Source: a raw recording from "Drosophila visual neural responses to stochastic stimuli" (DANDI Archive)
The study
The authors image neurons of the motion-detection circuit in the optic lobe of living fruit flies during visual stimulation. They alter ion channel expression in single cell types to ask how the timing of excitatory and inhibitory inputs to the direction-selective T4 and T5 cells relates to speed tuning.

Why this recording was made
It is one of many in the collection, made to measure the response dynamics of individual cell types with and without manipulation. This is a female control fly with no manipulation listed (Tm3_ArcLD). Two-photon imaging (930 nm) shows Tm3, medulla neurons that excite T4, carrying the voltage indicator ArcLight, which dims slightly on depolarisation. One grey panel shows fluorescence; no structures are labelled. The session used visual stimuli, but what was shown during this clip is not stored. The excerpt runs from 0 to 59.69 s on the clip's own clock (195 frames, each averaging 4 raw frames, about 0.31 s apart, assuming 13 Hz; the file's series header says 3 Hz). Averaging hides fast signals, and voltage changes may be too small to see. Frames appear already motion-corrected, so black margins or jumps can occur; stripes or uniform flicker are probably stray stimulus light. Contrast is fixed, smoothing is 1 px, bleaching is uncorrected, the scale is unknown, and the view may be rotated or mirrored. The clip was not chosen for its content and may be uneventful.

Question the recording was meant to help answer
How does the membrane voltage of Tm3 neurons vary over time during visual stimulation in an unmanipulated fly?

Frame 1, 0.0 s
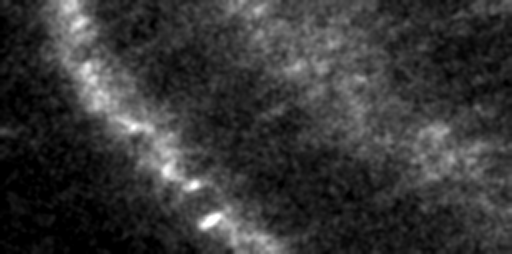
Tm3 neurons carry information about brightening through the fly's medulla. From other work, each Tm3 gathers input mainly from the lamina neuron L1 in the outer medulla, responds to light increments with a graded depolarisation, and sends its axon through the deep medulla, where it excites T4 dendrites with acetylcholine, and on to the lobula. Because Tm3 cells repeat across retinotopic columns, their arbors line up into layers. T4 compares inputs that differ in position and timing, so the time course of Tm3 voltage helps set its speed tuning. This unmanipulated fly provides the baseline: ArcLight in the Tm3 membrane should dim slightly when the cells depolarise and brighten when they hyperpolarise.

Here, Tm3 membrane forms a narrow, curved, beaded layer and, across a darker gap, a broader, fainter one. The narrow layer is probably a sheet of axon terminals in the deep medulla and the broad one outer-medulla arbors, but without landmarks the reverse, or a lobula layer, remains possible. The brightest beads are probably swellings or neurites packed with labelled membrane, or trapped indicator. Their brightness reflects expression and membrane density as well as voltage, so one frame cannot show whether these cells are resting or responding.

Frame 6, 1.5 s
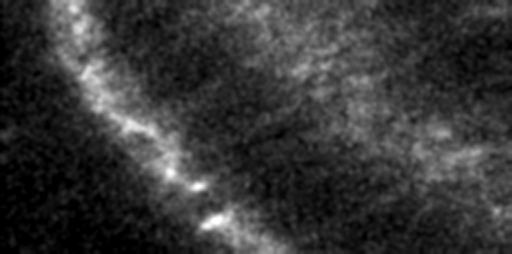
The Tm3 population shows no clear voltage response over these 1.5 s. Averaged over each layer, the membrane signal stays within about 1.5% of its slow trend, little more than photon noise allows. The small brightness differences between beads come and go from frame to frame without a lasting dimming or brightening. This does not mean the cells are silent. ArcLight typically changes by only a few percent for graded potentials like those of Tm3, and a response of a few hundred milliseconds would be largely blurred within one averaged frame. Columns viewing different parts of the stimulus could also depolarise at different times and cancel across the layer.

The two brightest beads in the narrow layer stay in place, but their outlines vary, and the larger one intermittently shows a thin extension toward the dark gap. It is probably a neurite swelling with a process leading off it. Photon noise alone would change an outline this much from one frame to the next, so neither growth nor a change of focus is needed to explain it.

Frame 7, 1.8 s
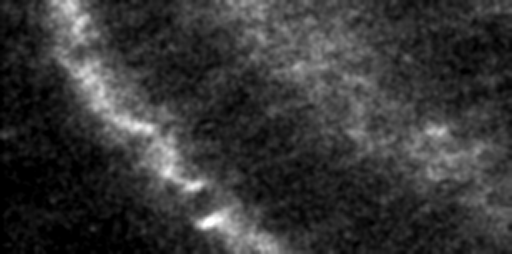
The Tm3 cells give no readable voltage response over this 0.3 s: the average signal of each layer changes by about 0.2% or less. The labelled neuropil shifts slightly as a whole: the beads of the narrow layer and the brightest patch of the broad layer all move a short way in the same direction. Neurites do not relocate together this fast, so the brain probably moved, perhaps with breathing or muscle activity, and motion correction left a remainder.

Within the narrow layer, the smaller bright bead dims and a faint strand now joins it to the next bead along the layer. The bead's peak falls by about 7%, roughly what photon noise produces between two frames, and the layer as a whole loses no sharpness, so neither a depolarisation nor a new focal section is needed. A real response should dim the membrane without changing its outline, and should last or recur.

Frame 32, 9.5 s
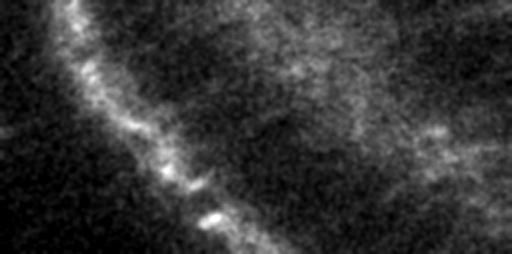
The Tm3 population does not hold perfectly steady over these 7.7 s: the two layers brighten and dim together by a few percent, too little to see by eye. Both are about 3% below their trend at 3.7 s, about 2.4% above it at 5.2–5.5 s, and about 2% below it for most of 7.4–8.9 s. Photon noise should move each layer by only about 0.7%, so the swings are real. A depolarisation shared across columns would dim both arbors this way, and Tm3 is a fairly fast ON cell in other work, but laser power or movement in depth could also scale both layers. Without stimulus times the cause stays open.

In the narrow layer, the smaller bright bead is weak at 4.0 s and recovers by 4.6–4.9 s, while the strand joining it to its neighbour fades and returns. At 9.5 s the neighbouring bead looks more compact and brighter. Such single-bead changes are mostly no larger than photon noise predicts, so they show neither growth nor a local response.

Averaged over this interval, several thin parallel fibres span much of the gap between the layers, as expected of columnar Tm3 axons joining two medulla arbors.

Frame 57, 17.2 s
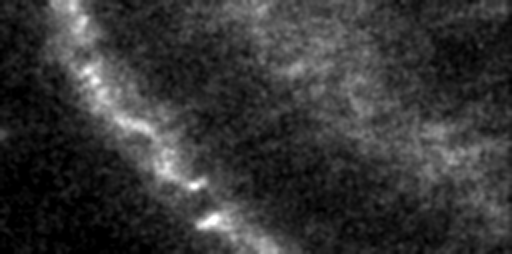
The Tm3 population shows no sustained voltage change through 17.2 s, but its layers again vary together by small amounts: both rise by about 2–3% at 13.5–13.8 s and return to their trend by 14.5 s. A shared hyperpolarisation would brighten both arbors, but the rise begins in a frame in which the brain moves and the layer loses sharpness, so movement may contribute. Slow bleaching is too weak to see by eye over this interval, so it is unlikely to be masking a large opposing voltage shift.

Local signals in the narrow layer also vary. The upper group of beads blurs together around 12–15 s and separates again by 17.2 s, while an elongated strand farther along briefly concentrates into a bright spot at 14.8 s, then spreads out again. The blur at 13.5 s affects the whole layer and fits movement; the other changes are brief and mostly within what photon noise produces. The strand is probably a neurite running along the layer; in other work Tm3 arbors extend beyond one column, which would fit. The compact neighbouring bead noted at 9.5 s has softened, which supports reading that brightening as temporary.

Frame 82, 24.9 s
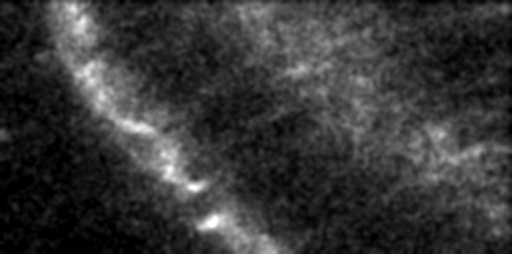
The Tm3 population shows its clearest swing so far, although it is too small to see by eye: both layers rise about 3% above trend at 17.8–18.5 s, then fall about 2% below it at 18.8–19.7 s before recovering. An ON cell that hyperpolarised and then depolarised would change ArcLight in this order. However, the brain shifts slightly and the layer softens at 18.2 s, and movement in depth can brighten and dim both layers too, so this cannot be called a voltage response. The level at the end shows little bleaching.

The larger bead in the narrow layer splits into two lobes at 18.5 s and merges again, while the strand along the layer fades around 19.7 s and recovers by 22.5 s. The strand's fade falls within the shared dimming, but changes of this size in one bead or strand are also expected from photon noise.

At 24.9 s, a thin neurite stands out beside the brightest patch of the broad layer, and a fainter streak runs obliquely through the gap, with a hint of it at 19.7 s. Averaging this interval shows such streaks to be steady, parallel fibres running between the two layers. They are probably Tm3 axons, which favours reading the layers as the two medulla arbors.

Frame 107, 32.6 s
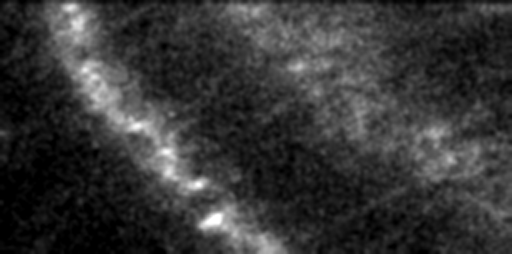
The Tm3 population shows no long dimming through 32.6 s. Both layers sit slightly above their trend at 24.9–26.8 s and again by about 1–3% at 32.0–32.6 s. These small shared rises have the sign of hyperpolarisation, but laser power or movement in depth could produce them as well.

The whole narrow layer softens briefly at 28.3 s and at 30.8–31.1 s, which fits movement of the brain within those averaged frames, since voltage should not blur membrane. The bead group next to the smaller bright bead still looks diffuse at 31.4 s, then resolves into two compact spots at 32.6 s. The layer as a whole is no sharper than average then, so the two spots need no special explanation beyond photon noise.

The thin neurite beside the broad layer's brightest patch fades after 24.9 s and partly returns around 31 s. At 32.6 s a streak crosses part of the gap, in the direction of the fibres that run between the layers. Averaged along their length, these fibres keep about the same contrast, so the streaks come and go mainly because single frames are noisy. Parallel fibres fit columnar Tm3 axons.

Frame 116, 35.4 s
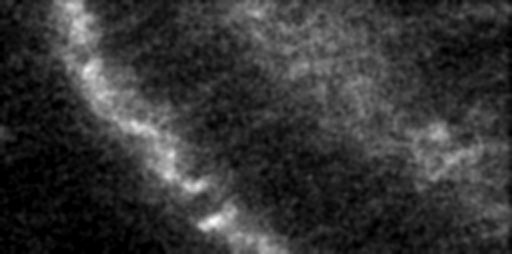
The Tm3 population ends this interval with a brief dimming: between 35.1 and 35.4 s the average signal of each layer falls by nearly 4%, from slightly above trend to about 1–3% below it. This is larger than photon noise and has the sign of depolarisation. The two compact spots noted at 32.6 s blur together by 33.2 s, then partly separate again, which is within the variation noise produces.

At 35.4 s, the smaller bright bead and several neighbours soften and dim. Part of this belongs to the dimming of the whole layer, but the layer also loses sharpness in the same frame: the larger bead extends toward the gap, as it did around 33.5 s, while an oblique neurite looks sharper in the broad layer's brightest patch. Movement within the averaged frame, perhaps partly in depth, explains dimming and softening together. A small depolarisation could be mixed in, but one frame cannot separate them.

The streak across the gap at 32.6 s is not clear afterwards. Averaged along their length, the gap fibres persist, so this probably reflects noise rather than loss of an axon.

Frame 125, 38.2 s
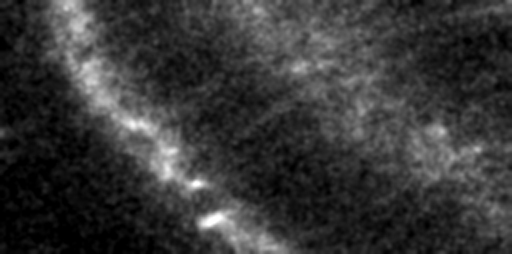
The Tm3 population recovers from the dimming at 35.4 s: both layers remain about 1–2% below trend at 35.7 s, then rise to about 2% above it at 37.2 and 38.2 s. No large, sustained depolarisation shared across columns remains. The smaller bright bead is compact by 36.9 s, spreads at 37.2 s, then becomes compact and bright again. At 37.2 s the whole layer is slightly soft even though its total signal is high, so the bead's spreading there fits movement rather than depolarisation. The larger bead also changes length repeatedly, and the oblique neurite in the broad layer's brightest patch loses its sharp outline after 35.4 s; changes of this size are expected from photon noise.

At 38.2 s, a faint process runs obliquely through part of the gap toward the broad layer, with a hint in about the same place at 36.3 s. It lies among the parallel fibres that persist between the layers, so it is probably a Tm3 axon. Its clearer appearance probably reflects noise in single frames rather than growth.

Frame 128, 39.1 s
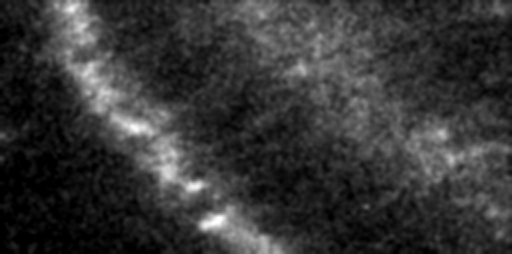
The Tm3 population shows no clear voltage response over this 0.9 s: both layers start about 2% above trend and drift back toward it. The smaller bright bead lengthens at 38.5 s, is weakest and appears joined to its neighbour by a short strand at 38.8 s, and is compact and nearly recovered at 39.1 s. The two spots in the adjoining group blur together over the same frames. Dimming fits depolarisation in sign, but both the dimming and the changes in outline are no larger than photon noise produces in a bead of this size, so they carry little information about voltage or focus.

The process crossing the gap is fainter at 38.5 s and hard to follow afterwards. A Tm3 axon would not vanish this fast, and the gap fibres keep their contrast when averaged along their length, so single-frame noise probably hides it. At 39.1 s a thin neurite extends from the broad layer's brightest patch, away from the narrow layer. It was partly visible at 38.2 s, so it is probably a standing neurite that this frame happens to show well, not new growth.

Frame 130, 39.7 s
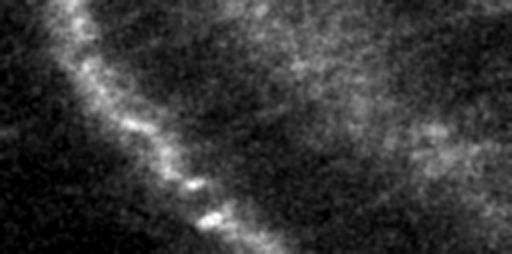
The Tm3 population gives no shared voltage response over these 0.6 s: by 39.7 s the broad layer is about 3% above its trend while the narrow layer is at its own. The beads of the narrow layer change in different ways. The smaller bright bead stretches toward the gap and dims slightly at 39.4 s, then is compact and bright again at 39.7 s. Its neighbour does roughly the opposite, sharpening at 39.4 s and then softening. Neighbouring columns can differ in voltage, so opposite signs alone would not rule out activity, but changes of this size are what photon noise produces in single beads. A slight shared displacement of the beads and the broad layer's brightest patch fits residual brain movement, without a measurable loss of sharpness.

The thin neurite extending from that patch at 39.1 s is already weaker at 39.4 s and is hard to separate from the surrounding arbor by 39.7 s. Retraction would not be this fast, so noise probably obscures a standing neurite, supporting the earlier view that it had not grown.

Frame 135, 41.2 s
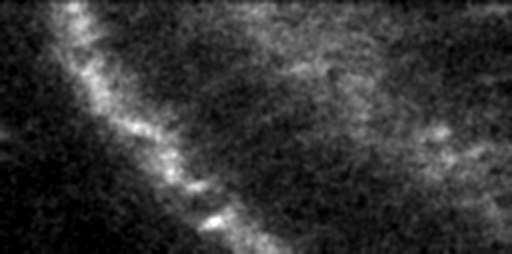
The Tm3 population is quiet over these 1.5 s: the average signal of both layers stays within about 1% of trend, close to photon noise, so any shared voltage change is very small, brief or unsynchronised across columns. In the narrow layer, the smaller bright bead alternates between compact (40.3 s) and drawn out toward the gap (40.0 and 40.9 s), and is dimmer at 41.2 s. That last dimming has the sign of depolarisation, but it occupies one frame, matches earlier fluctuations and is not shared by the layer. The adjoining bead group blurs at 40.3 s and resolves into two spots by 40.9 s, while the larger bead changes outline. Photon noise is enough to explain such changes; the layer does not lose sharpness, so focus shifts need not be invoked.

A faint oblique streak in the gap near the broad layer, hinted at 39.7 s, is somewhat clearer at 40.3–40.6 s and then hard to follow. Averaging this interval shows a fibre there, one of several parallel ones between the layers. It is probably a Tm3 axon whose visibility in single frames is limited by noise.

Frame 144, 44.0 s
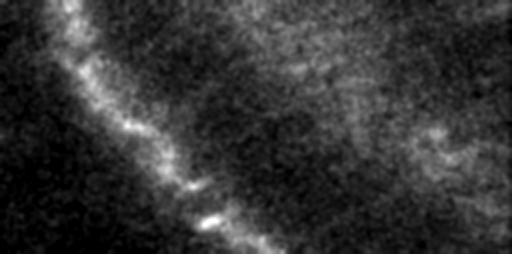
The Tm3 membrane dims in both layers from 42.5 s and stays dim to 44.0 s. The average signal drops by about 2–3% within one averaged frame, and all six frames lie about 1–4% below trend, a longer dip than any before it. It is too small to see by eye but exceeds the photon noise expected of a layer average. A small depolarisation shared across columns would look like this, with membrane dimming in both arbors. Lower laser power or movement in depth would also dim both layers, and no stimulus times are available to choose between them. The layers are not displaced consistently, and most of these frames are not clearly softer.

Individual neurites follow the dip unevenly. The smaller bright bead's dimming at 41.2 s was brief: the bead is bright again by 41.8 s. At 43.1–43.4 s this bead, the adjoining group and the larger bead are dimmer together, partly with a loss of sharpness at 43.4 s. The larger bead has recovered by 44.0 s.

By 44.0 s, the beads and the broad layer's brightest patch have moved slightly in the same direction, consistent with residual brain movement. The smaller bead's thin extension toward the gap is within noise.

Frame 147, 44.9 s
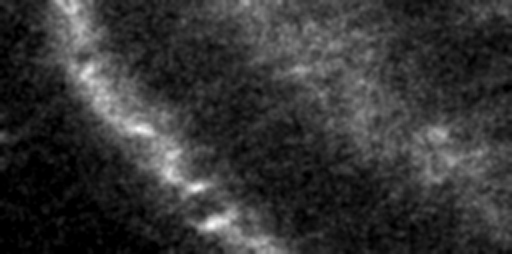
The Tm3 membrane remains dim over this 0.9 s: both layers stay about 1–3% below trend, continuing the dip that began at 42.5 s. The dip has now lasted about 2.5 s, which fits a small shared depolarisation better than the single-frame flickers do, although a change in laser power or depth is still possible.

At 44.6 s several neurites of the narrow layer lose their bright peaks together: the strand along the layer, the bead group and the smaller bright bead all soften. Here the signal spreads out as the peaks weaken, while the smaller bead's total signal is kept, and sharpness falls across the whole layer by more than noise explains. Blurring by a brief brain movement within that averaged frame is therefore the better explanation of the lost peaks, on top of the longer dip. The strand and smaller bead are compact again by 44.9 s while the group resolves back into two spots.

The larger bead becomes longer and about 10% less intense by 44.9 s, extending toward the gap as it has before. The brain shifts slightly in that frame, so movement probably adds to noise here.

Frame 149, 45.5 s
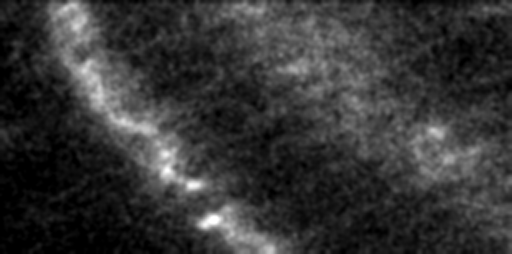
The Tm3 membrane brightens abruptly across both layers between 45.2 and 45.5 s. At 45.2 s each layer is nearly 4% below trend, the lowest point of the dip that began at 42.5 s; one averaged frame later each is slightly above it, a rise of more than 4%. This ends about 3 s of dim signal. Repolarisation of Tm3 cells after a shared depolarisation would look like this, as might an ON cell's return when light dims. The matching steps in both arbors would equally fit a change in laser power, and a slight brain movement at 44.9–45.5 s means that movement in depth cannot be excluded.

In the narrow layer, the smaller bright bead stretches toward the gap and dims at 45.2 s, then is compact and bright at 45.5 s, when the adjoining group also resolves into two sharp spots. The larger bead, drawn out at 44.9 s, is already more compact and brighter by 45.2 s. The shared rise adds to these changes, but the sharpening of individual beads does not report voltage; noise and a little less blurring can account for it. The strand farther along the layer loses its bright centre and spreads along its length, against the trend of the layer.

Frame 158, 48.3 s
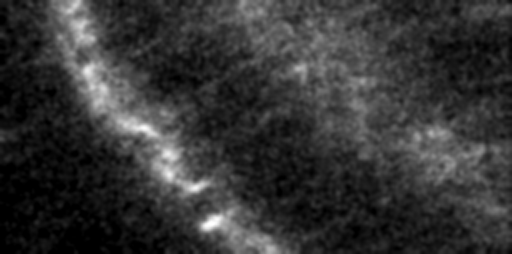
The Tm3 population stays near its average signal through 48.3 s, with both layers mostly within 1–2% of trend, so any shared voltage change here is very small, brief or unsynchronised across columns. In the narrow layer, the strand that had spread at 45.5 s regains a bright centre by 46.2–46.5 s, flattens at 47.4 s and brightens again by 48.0–48.3 s. A bead farther along the layer follows a similar course, sharpening at 46.5–46.8 s, fading at 47.4 s and returning by 48.3 s. Their shared dip has the sign of a brief depolarisation, but neither layer dims as a whole at 47.4 s, the larger bead stays bright and lengthens, and the layer keeps its sharpness. Photon noise in single beads therefore explains it better than either voltage or focus.

The smaller bright bead is drawn out into a curved process toward the gap at 48.3 s, having been compact at 48.0 s, which is too fast for growth. Faint, roughly parallel streaks in the gap at 47.4 and 48.3 s run in the direction of the persistent fibres between the layers and are probably Tm3 axons.

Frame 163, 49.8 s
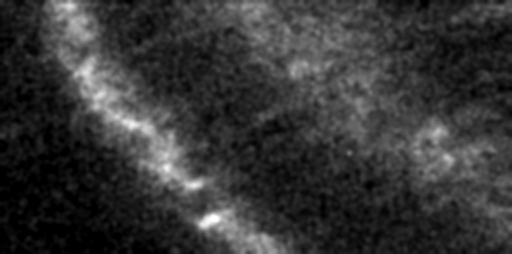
The Tm3 population shows only a brief shared dip: at 49.2 s both layers are about 2–3% below trend, and by 49.8 s they are back at it. One low frame could be a short depolarisation, but movement or laser power would look the same.

In the narrow layer, the bead group beside the smaller bright bead shows two spots at 48.3, 48.9 and 49.5 s, but is blurred or less clearly divided in the frames between. The smaller bead tends to weaken in those same frames, and the neuropil shifts back and forth slightly. This is a real but tiny displacement, perhaps from pulsation or muscle activity. The layer as a whole does not lose sharpness at 48.6 or 49.2 s, so the movement alone does not clearly account for the alternating spots; photon noise and the dip at 49.2 s probably contribute. Six frames cannot establish a rhythm, and a faster one could appear this slow at this sampling.

The larger bead lengthens toward the gap at 48.6–48.9 s, then shortens, again too quickly for growth. A short faint streak in the gap at 49.8 s lies about where one appeared at 48.3 s, among the persistent parallel fibres, and is probably part of a Tm3 axon.

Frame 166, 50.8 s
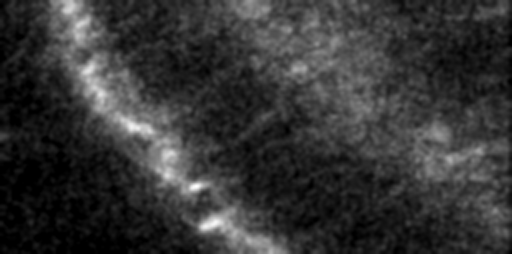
The Tm3 population dims slightly over this second: both layers go from more than 1% above trend at 50.2 s to about 2% below it at 50.8 s. Depolarisation has this sign, but the change is small and unsupported by any stimulus record. In the narrow layer, neighbouring neurites vary out of step: the bead group concentrates into one bright spot at 50.2 s and then spreads, while the smaller bright bead peaks at 50.5 s. The larger bead is drawn out and less intense by 50.8 s, partly with the rest of the layer. Separate columns could respond at different times, but changes of this size in single beads are mostly what photon noise produces. The smaller bead is brightest while the group is diffuse, so the two no longer vary together as they did up to 49.8 s.

The streak in the gap stays in about the same place throughout and becomes longer and clearer at 50.8 s, with a fainter, roughly parallel one nearby. Averaging these frames shows several such fibres between the layers, with spacing as expected of a columnar array. They are probably Tm3 axons, which favours two arbors of the medulla over a lobula layer.

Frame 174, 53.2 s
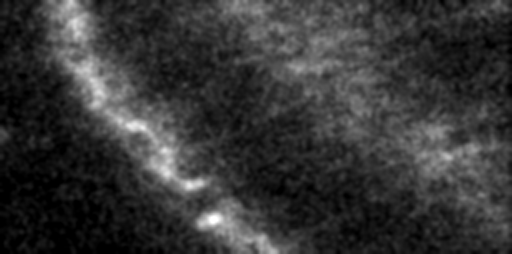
The Tm3 population keeps close to its average signal through 53.2 s; apart from a weak dip of 1–2% at 51.1 s, no dimming or brightening is clearly shared by the two layers. In the narrow layer, the bead group sharpens at 51.7 s, turns diffuse by 52.0–52.3 s, and concentrates again at its end nearest the smaller bright bead at 52.9 s. These changes are within the range of photon noise.

At 53.2 s the strand, the bead group and the smaller bead look like one nearly continuous curved chain, while the larger bead, elongated until 52.9 s, becomes shorter and rounder. Both beads also shift slightly in the same direction, and texture in the broad layer looks drawn out. The shift is one of the largest so far and the layer is measurably softer in this frame, so a small brain movement probably explains these simultaneous changes; voltage would not reshape membrane. Blurring can join separate beads, so the chain is not evidence that they belong to one cell.

The gap streak is hard to see from 51.1 s, but the fibres between the layers keep their contrast when averaged along their length, so noise rather than loss of the axon explains this.

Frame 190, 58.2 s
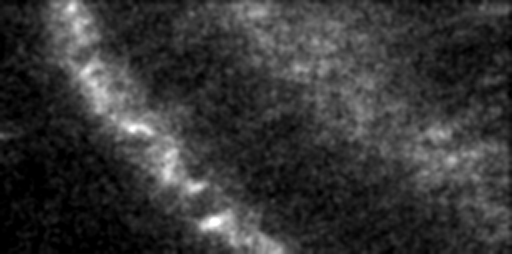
The Tm3 population keeps close to its average signal through 58.2 s, with no sustained shift common to both layers in these 5 s. Brief graded responses could still be present; revealing them would probably require averaging each column's signal over repeats of a known stimulus. Bleaching over the clip so far is only a few percent.

The main event is mechanical: at 53.8 s the brain makes its largest displacement so far and the narrow layer softens strongly for one averaged frame, without an evident change in total signal. Movement of this kind reshapes beads without any change in voltage, and its cause, perhaps muscle activity, is not visible.

The near-continuous chain seen at 53.2 s partly re-forms at 55.7 s but is broken up at 57.2–58.2 s, weakening the case for one continuous neurite. By 58.2 s the strand is compact and bright while the smaller bead has weakened; the larger bead, drawn out at 54.2–57.2 s, is rounder again. Photon noise is enough for these mixed changes.

An oblique neurite beside the broad layer's brightest patch is clear at 54.8–55.7 s, then fades. Oblique streaks in the gap at the same times belong to the parallel fibres that join the layers in the interval average, probably Tm3 axons.

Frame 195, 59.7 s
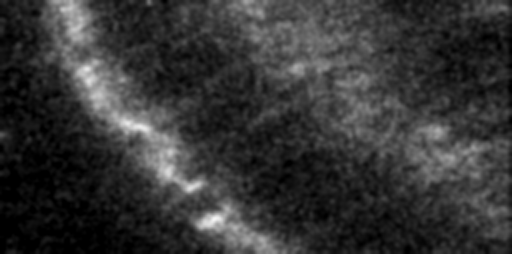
The Tm3 population ends the clip close to its average level: both layers stay within about 2% of trend from 58.5 s, and the last frame is only about 1% low in the narrow layer and at trend in the broad one. At 59.7 s the larger and smaller beads weaken by about 7–8% from the frame before. A shared depolarisation might look similar, but the strand only spreads out without losing total signal, the broad layer does not dim below trend, and the brain shifts slightly as the layer softens. Movement plus photon noise therefore remains likelier.

A thin link joins the bead group to the smaller bead at 58.8–59.1 s, is weak at 59.4 s when that bead is compact, and returns at 59.7 s. Its recurrence in the same place suggests a real neurite made more or less visible by noise and movement, though not necessarily one cell. Oblique streaks in the gap at 58.5, 59.1 and 59.7 s run in the direction of the persistent parallel fibres between the layers. They are probably Tm3 axons, which favours the reading of two medulla arbors, although which is the deep one is inferred from shape rather than from landmarks.

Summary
Tm3 neurons depolarise when light increases, largely through L1 input, and in other work they provide putatively cholinergic, excitatory synapses to T4 dendrites in the deep medulla (PMC5435463). Their voltage time course therefore helps set T4's speed tuning. ArcLight in Tm3 membrane should dim slightly on depolarisation. Here, Tm3 membrane forms a narrow beaded layer and a broad, fainter one across a darker gap. Averaged over time, several thin parallel fibres run between the layers, as expected of columnar Tm3 axons joining two medulla arbors. The narrow layer is probably the deep-medulla terminals and the broad one the outer arbors, which have wide collaterals in other work; no landmark confirms this.

Over 59.7 s both layers lose only about 2–3% of their signal, so bleaching is slight. Around that trend they brighten and dim together by up to about 4%, too little to see by eye. The clearest swings are a rise then fall at 17.8–19.7 s and a dip of about 2% from 42.5 to 45.2 s that ends in one averaged frame. Single beads vary more, but mostly no more than photon noise predicts. Real softening from brain movement is brief, for example at 44.6, 53.2 and 53.8 s.

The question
This movie only partly shows how Tm3 voltage varies. It argues against a large voltage change lasting much of the minute and shared across columns. It does contain a small signal common to both layers: their traces correlate at about 0.77, and each varies by about 1.4%, twice what photon noise should give. Shared depolarisations and repolarisations of Tm3 could produce this, since ArcLight signals may be only a few percent. So could laser power or movement in depth; in-plane movement accounts for roughly a sixth of the variance. Faster responses would blur within averaged frames, and columns responding at different times could cancel. Without stimulus times, no change can be assigned to light.

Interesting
1. Both layers dim by about 2% at 42.5 s, stay low for about 3 s, then rise by more than 4% between 45.2 and 45.5 s. A shared depolarisation that ends abruptly would fit, but so would a change in laser power or depth, and a dip this deep is only marginally unusual given the slower fluctuations in the trace (p about 0.07). Aligning it to the stimulus record, with a voltage-insensitive marker imaged alongside, would decide.

2. Parallel fibres cross the gap and keep about the same contrast throughout, although single frames show them only in fragments. They are probably Tm3 axons; the apparent coming and going is mostly noise. I am fairly sure they are real neurites, less sure which layer is deep. A z-stack including the medulla's edges would settle it.

3. Two beads stay brightest for most of the minute. They could be large swellings, unusually strong expression or trapped, unresponsive indicator; I cannot choose between these. A second membrane marker would test the first two, and motion-corrected responses to repeated flashes would show whether the beads report voltage like their neighbours.

